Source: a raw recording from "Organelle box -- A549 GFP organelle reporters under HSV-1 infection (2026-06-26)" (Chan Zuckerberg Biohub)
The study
Live A549 human lung adenocarcinoma cells, each well carrying one GFP-tagged organelle marker, are left uninfected or infected with mCherry-tagged herpes simplex virus 1 (HSV-1) and imaged on a spinning-disk confocal.

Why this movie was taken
It is one of 32 infected fields (wells B1 and C1, MOI 3) filmed with GFP-tagged NPM1, a nucleolus marker; 9 uninfected fields (well A1) are the control. The collection pairs organelle reporters with infection; this field was not chosen for what it shows. Four panels of one field: top left, NPM1-GFP (maximum projection, which may not span the cells' whole depth); top right, label-free phase, one plane; bottom left, the virus's mCherry, which fills infected cells, one plane; bottom right, Hoechst (DNA), one plane. There are 7 frames, at 0, 3, 6, 9, 12, 15 and 18 h after virus was added; 0.352 µm per pixel. Cells can move, divide or detach unseen between frames. Fluorescence is reduced in size, at fixed contrast with gamma 0.7; the brightest parts can saturate. Bleaching, drift and focus are not corrected.

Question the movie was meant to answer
Over 18 h after virus is added, do the NPM1-GFP signal, the DNA stain, the viral mCherry signal and cell shape change, and if so when and in which cells?

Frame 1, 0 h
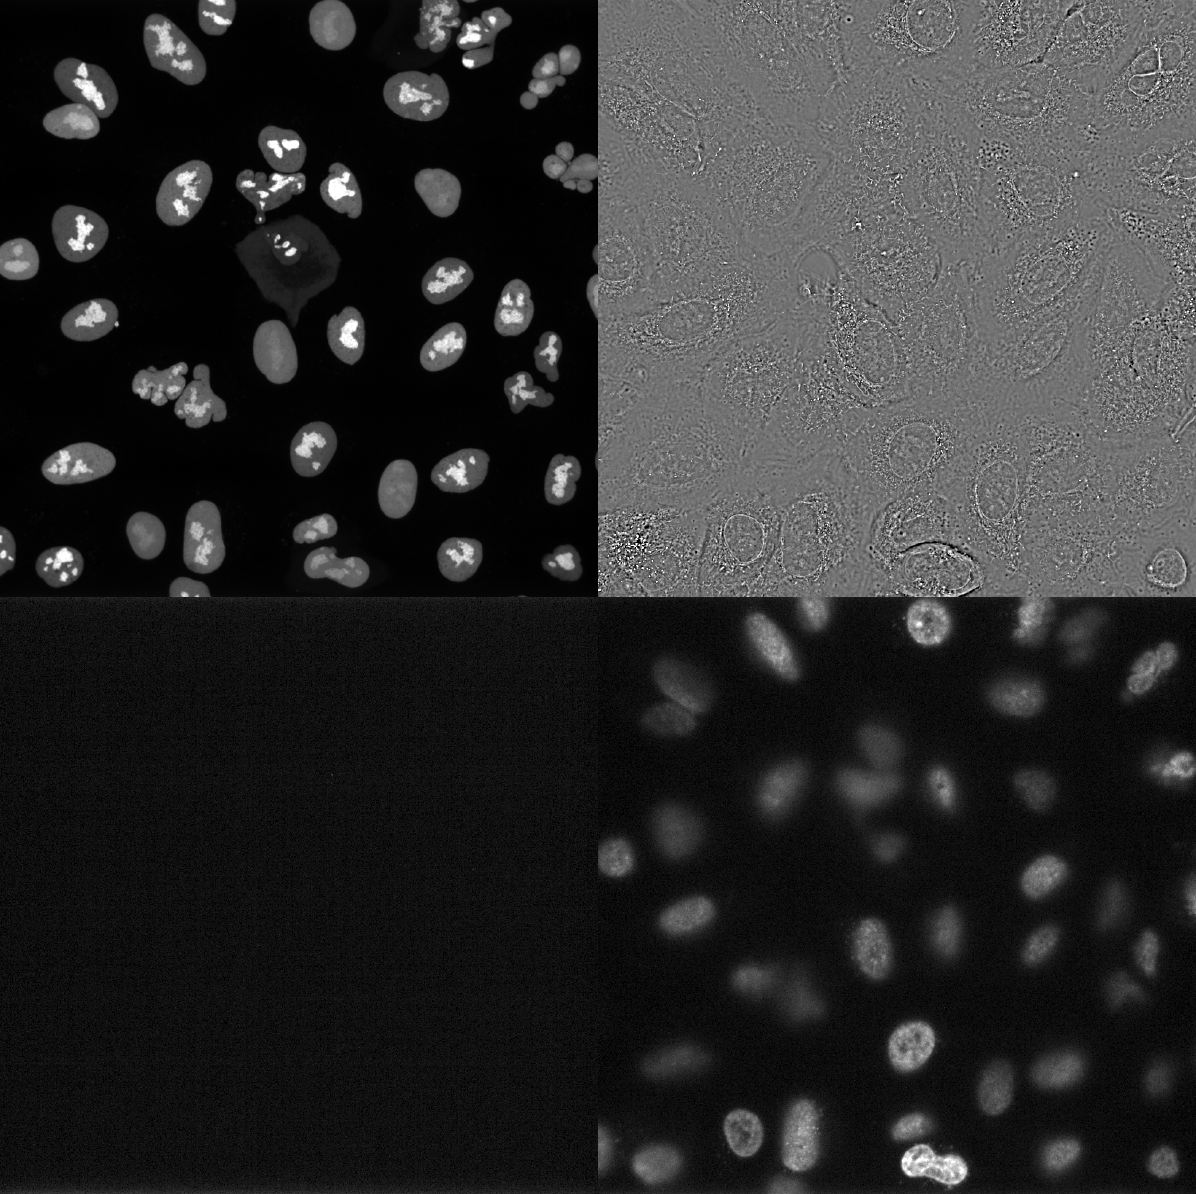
These A549 cells form a flat, nearly continuous epithelial sheet, and each reports its nucleolus through NPM1-GFP. NPM1 is an abundant phosphoprotein that helps make up the nucleolus's outer granular component, where ribosomal subunits are assembled, and it exchanges constantly with the nucleoplasm. Its distribution therefore reports on nucleolar organisation. HSV-1 replicates its DNA in the same nucleus: in other work, its replication compartments expand, push host chromatin to the margin and disrupt nucleoli, while host transcription is suppressed. The experiment asks when, and in which cells, this happens here.

At 0 h no cell has detectable viral mCherry, as expected before viral genes have been expressed, so this frame serves as the field's own baseline. Most nuclei hold compact, irregular NPM1-rich nucleoli above a dimmer nucleoplasmic pool, and Hoechst fills the nuclei without obvious margination. The cells are already varied, however. Several nuclei show nearly even NPM1 with faint or no nucleoli, several are lobed or fragmented, probably from earlier faulty divisions, and one central cell carries NPM1 in its cytoplasm too. Because these features precede any viral signal, they can't be credited to infection later. Some even-looking nuclei may simply have nucleoli outside the projected depth.

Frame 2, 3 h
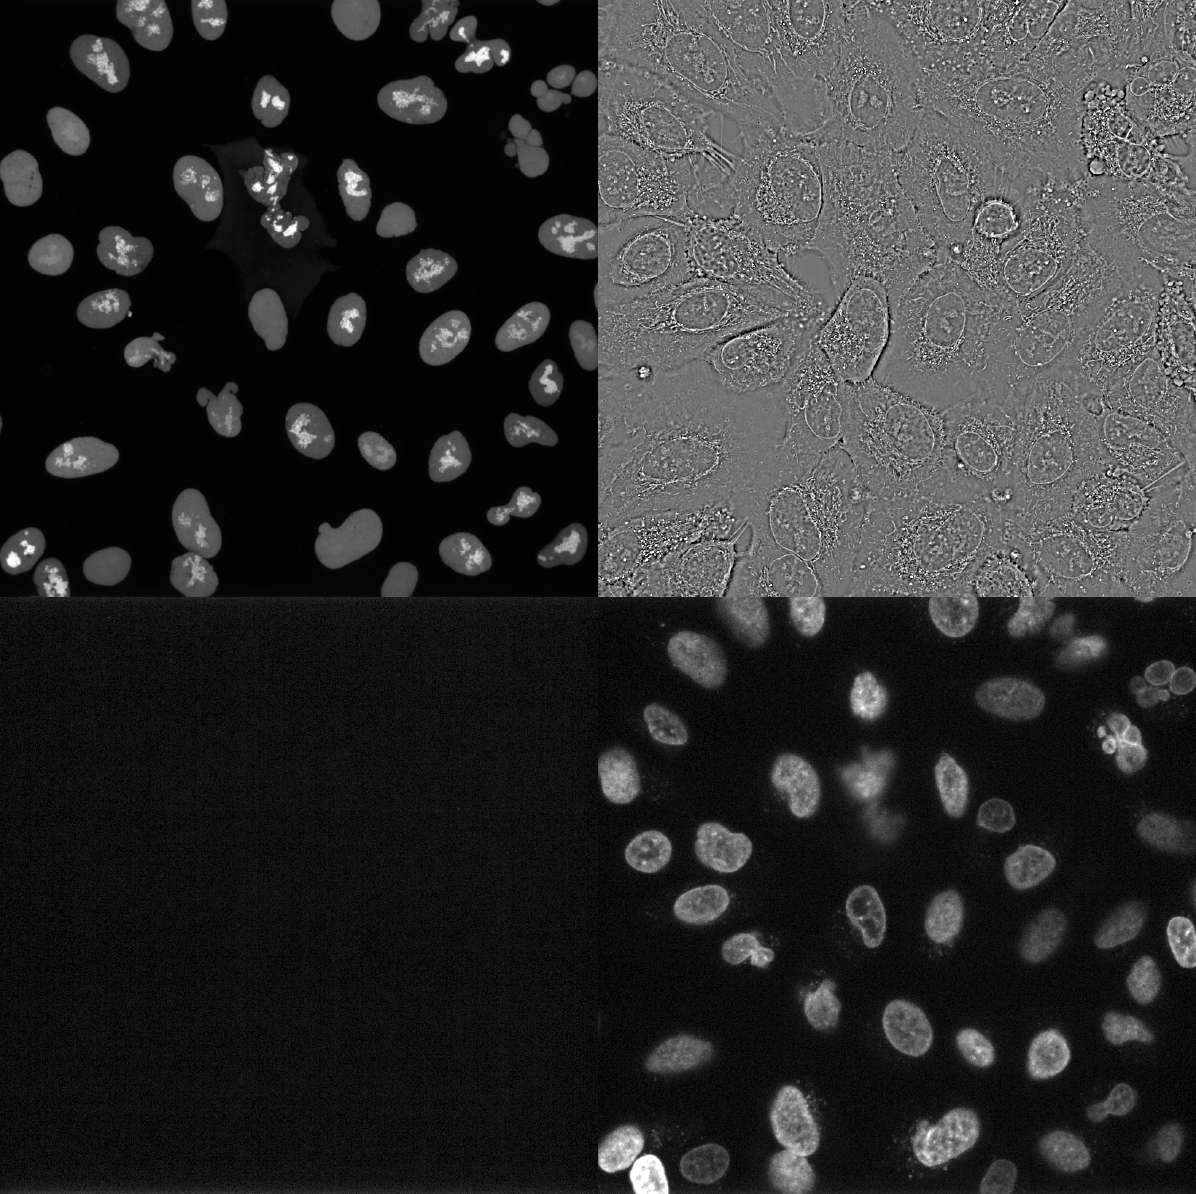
Nucleoli loosen across much of the sheet before any viral mCherry is detectable. In many traceable nuclei, the compact NPM1-rich masses become lacy, granular clusters, dimmer against a nucleoplasmic pool that is only slightly weaker. Across nuclei, the median contrast of the brightest NPM1 over this pool falls from about 3.8-fold to 3.0-fold. Bleaching alone should dim both, so NPM1 is probably redistributing as the granular component becomes less cohesive, although saturation and projection depth limit that reading. Other nuclei keep compact nucleoli.

Uninfected wells filmed on the same schedule keep compact nucleoli at 3 h with unchanged contrast, so the imaging routine alone doesn't explain the loosening. Incoming virus or early viral gene expression preceding visible reporter is the likelier cause, though something else in the inoculum isn't excluded.

Hoechst still fills most nuclei, its crisper texture probably reflecting focus. One evenly NPM1-labelled central nucleus now has DNA-poor pockets and a bright rim; these could be nucleoli lacking NPM1 enrichment or early viral compartments. Its cell has compacted, and a neighbour, probably traceable from 0 h, has rounded around a small nucleus without condensed mitotic chromosomes. The first small gaps open in the sheet.

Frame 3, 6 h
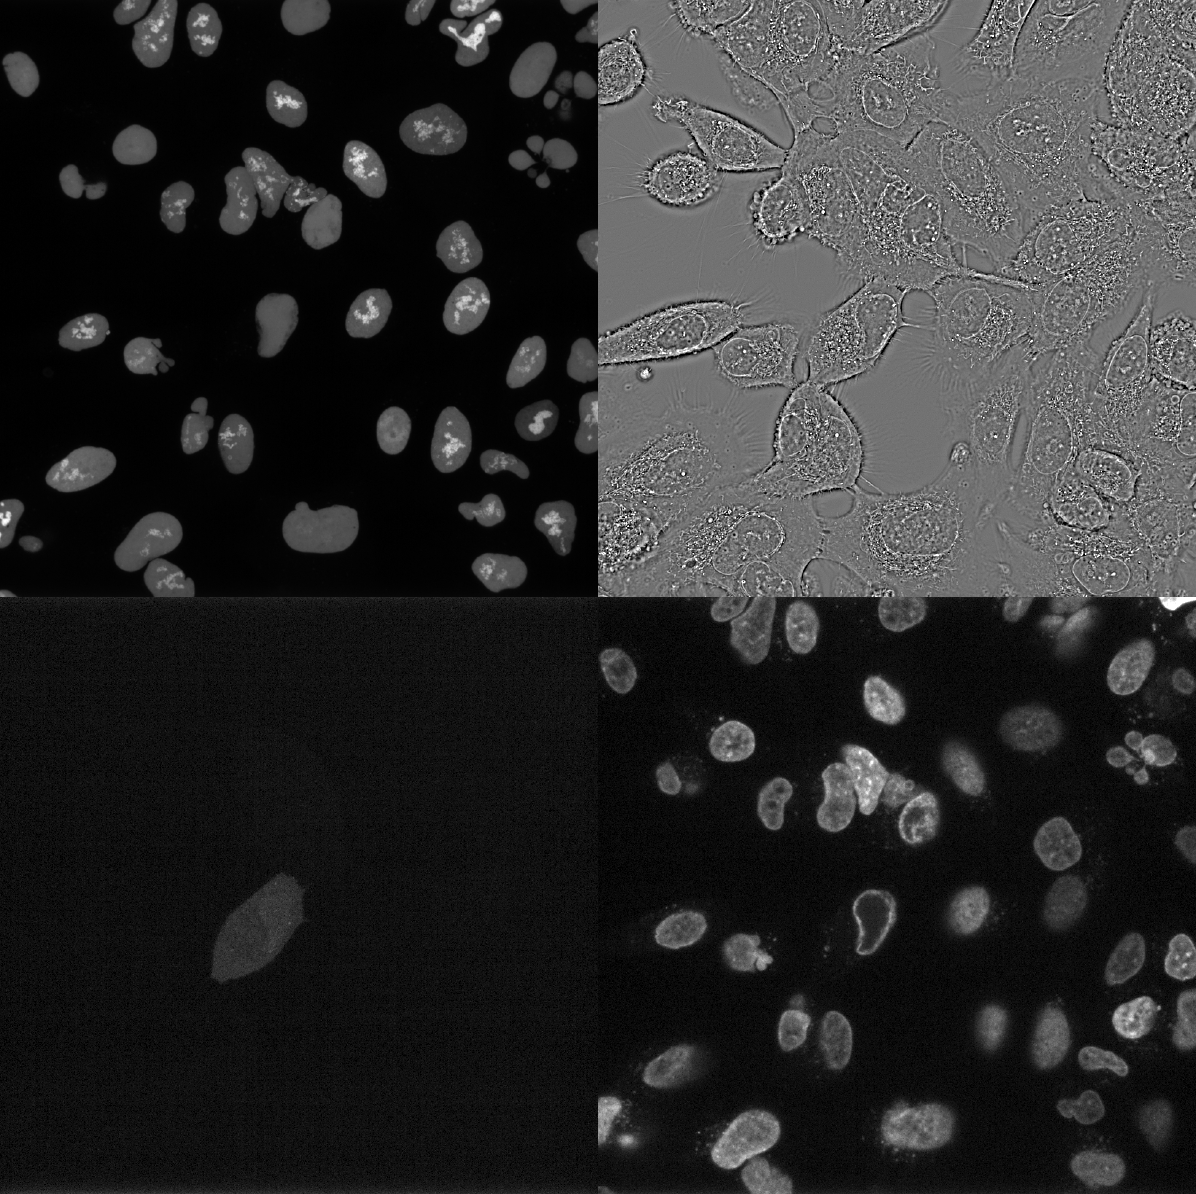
The first cell to show clear productive infection is the central one flagged at 3 h: viral mCherry now fills its compact, spindle-shaped body, and its Hoechst signal has collapsed into a thin peripheral rim. Continuity with the earlier DNA-poor pockets favours their having been early viral compartments that merged and pushed host chromatin outward, though no marker labels viral DNA here. NPM1 still spreads evenly through this nucleus, but it did so before mCherry appeared. Even NPM1 alone doesn't mark infection: the large indented nucleus lower in the field is also even, yet keeps its DNA filled and lacks mCherry. A second cell, broad and spread in the crowded upper cluster, carries mCherry barely above background, more than tenfold weaker. An even nucleus in that cluster now shows DNA-poor pockets inside a bright rim.

Elsewhere, nucleoli remain lacy. Many mCherry-negative cells have retracted on fine fibres, opening large gaps over roughly a tenth of the field. Uninfected sheets instead close their gaps over this period, so the retraction is probably a pre-reporter effect of infection. The cytoplasmic NPM1 seen earlier is no longer detectable in any cell.

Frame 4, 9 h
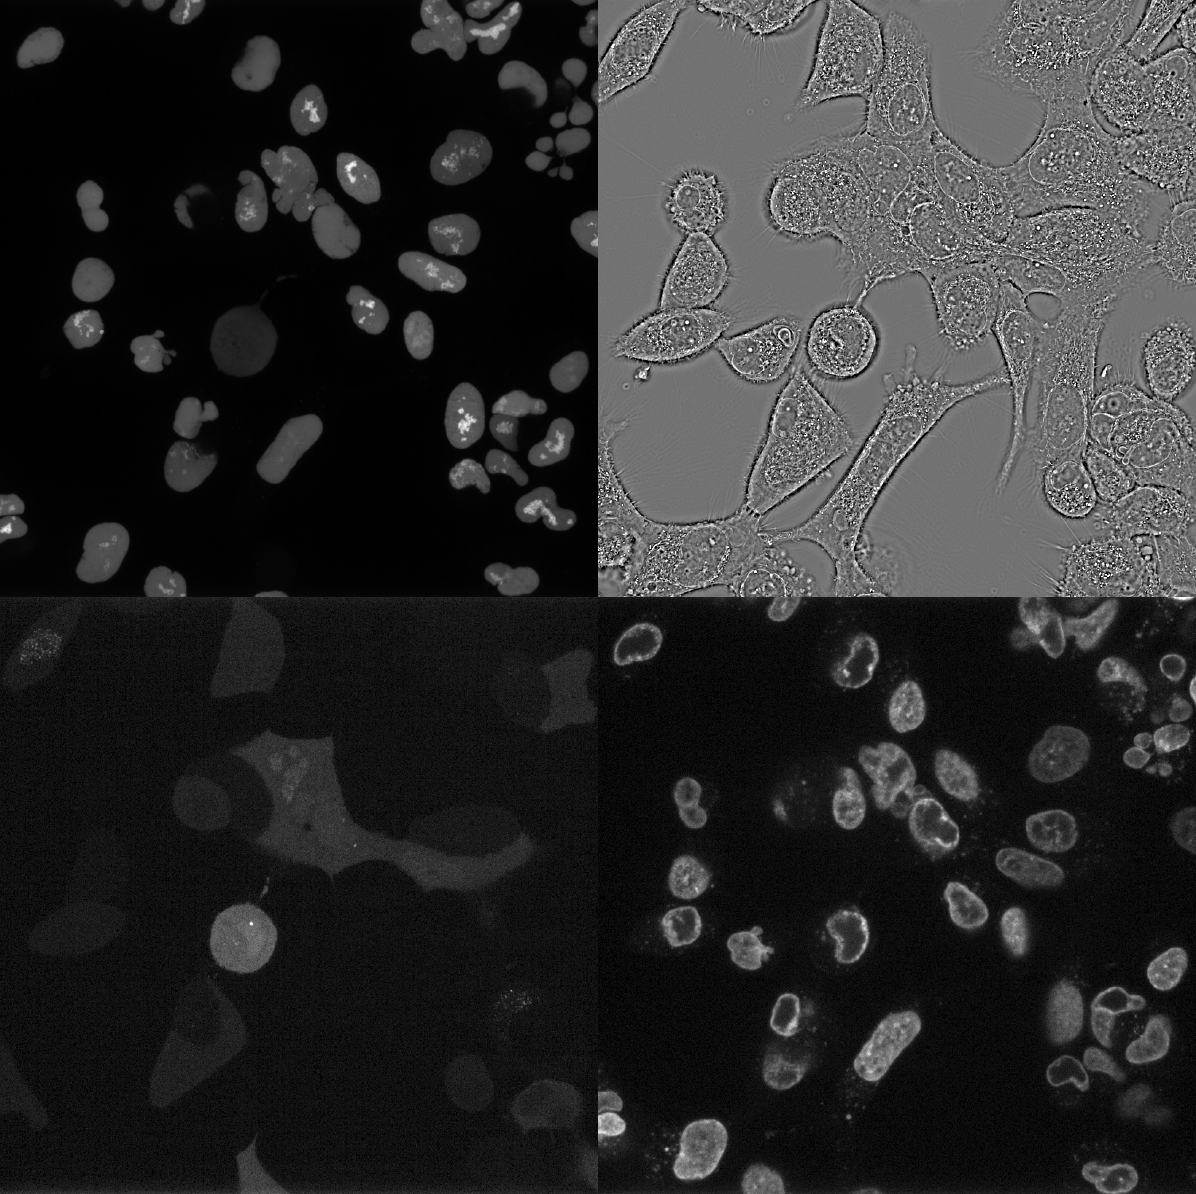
Productive infection is now spreading through the field: faint to moderate viral mCherry covers about half the nuclei, in well over a dozen cells, while the first positive cell has rounded on a retraction fibre and become the brightest. Its NPM1 now fills the whole cell, including the fibre, yet the marginated DNA remains a nuclear-sized rim. Uninfected cells release NPM1 at mitosis, when their chromosomes condense; this rim shows no such condensation. The nucleus has therefore stopped retaining NPM1 outside division, probably through a leaky envelope or altered transport.

The even-NPM1 nucleus flagged in the upper cluster now has a near-hollow DNA rim and lies in an mCherry-positive area, supporting those pockets as early viral compartments. In the lobed nucleus beside it, mCherry gathers in the DNA-poor interior. In two other nuclei, at the upper left and lower right, fine mCherry specks fill the hollow inside the DNA rim, so some tagged viral product accumulates in the nucleus.

Below the rounded cell lie two adjoining cells: a dimmer one with a hollow nucleus and even NPM1, and a brighter one with a largely filled nucleus and residual granules. mCherry level and nuclear change thus don't run in step.

Nucleolar loss isn't obligatory at this stage: a dimly positive spindle cell on the left keeps lacy NPM1 inside a DNA rim. The large even nucleus, probably the same one now elongated, remains filled and mCherry-negative.

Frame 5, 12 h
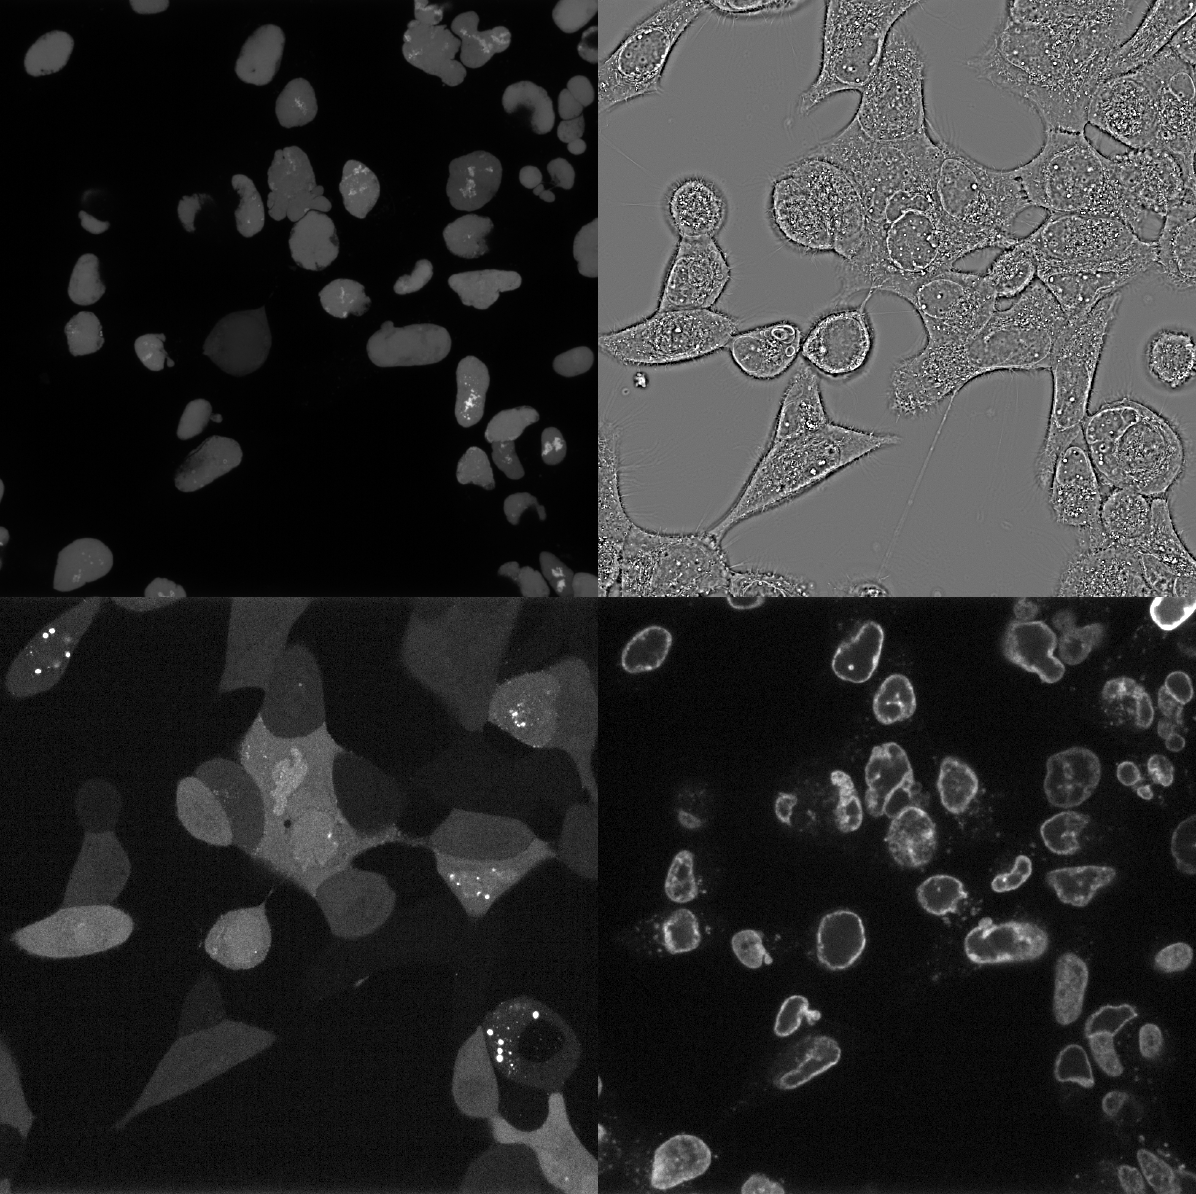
Most of the field now enters productive infection, and nucleolar loss, chromatin margination and viral mCherry increasingly coincide in the same cells. About two-thirds of nuclei now hold nearly even NPM1, against one-third at 9 h. The left spindle cell gives the clearest sequence: at 9 h it kept lacy NPM1 inside a DNA rim with dim mCherry; now mCherry is strong and NPM1 nearly even. Here margination preceded nucleolar dissolution, consistent with expanding replication compartments disrupting the granular component.

The large even nucleus, probably carried into the central cluster as its cell migrated and left a long trailing fibre, now has clumped, marginated DNA but barely detectable mCherry. In the lobed upper nucleus, mCherry remains concentrated in the DNA-poor interior. Bright mCherry puncta have formed inside several nuclei, often against the DNA rim; in the upper-left nucleus they replace the fine specks of 9 h, as if a tagged viral product had gathered into fewer, larger assemblies.

Some cells at lower right with little or no mCherry retain nucleoli and filled DNA. One nucleolated nucleus there lies in an mCherry-free disc, bounded by its own outline, within an mCherry-positive cell whose two nuclei or nuclear lobes are bent around it, probably a cell-in-cell structure. A rounded right-hand cell also lacks mCherry, so rounding alone doesn't mark productive infection.

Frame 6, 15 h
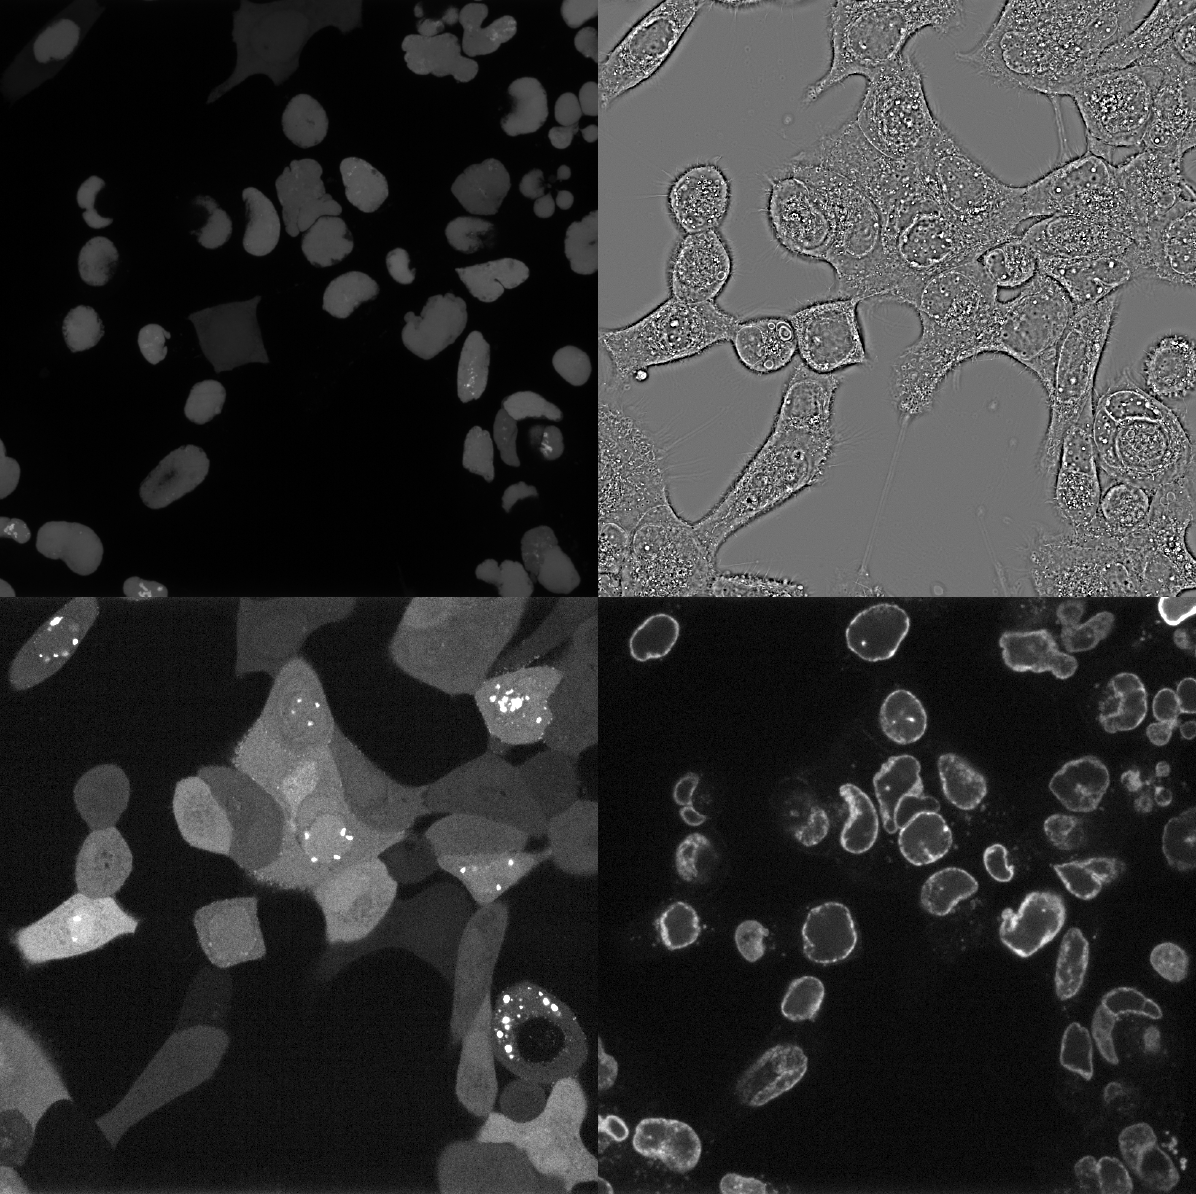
Most visible cells are now in productive infection, and nuclear retention of NPM1 is failing in more of them. At the top, a cell whose NPM1 was nuclear at 12 h now carries it throughout its body around a hollow DNA rim; the upper-left spindle cell shows a fainter cytoplasmic pool. Neither is among the brightest for mCherry, while the left spindle cell, now the brightest, still retains nuclear NPM1. Leakage therefore doesn't simply follow reporter level. The first infected cell has regained corners and attachments but stays compact, at about 475 µm² against 755 µm² at 6 h, so its rounding has reversed only in part.

Nucleoli survive mainly in scattered cells. The enclosed nucleus at lower right keeps its nucleoli inside the mCherry-free disc, while the surrounding cell's two nuclei or lobes are pressed into crescents around it.

mCherry puncta now appear inside further nuclei, notably in the central cluster, mostly against the DNA rim. Intranuclear viral protein assemblies are the likeliest reading. Some fluorescent tags on the small capsid protein VP26 are known to aggregate in the nucleus with capsids (PMC3432071), but which viral protein is tagged here isn't stated.

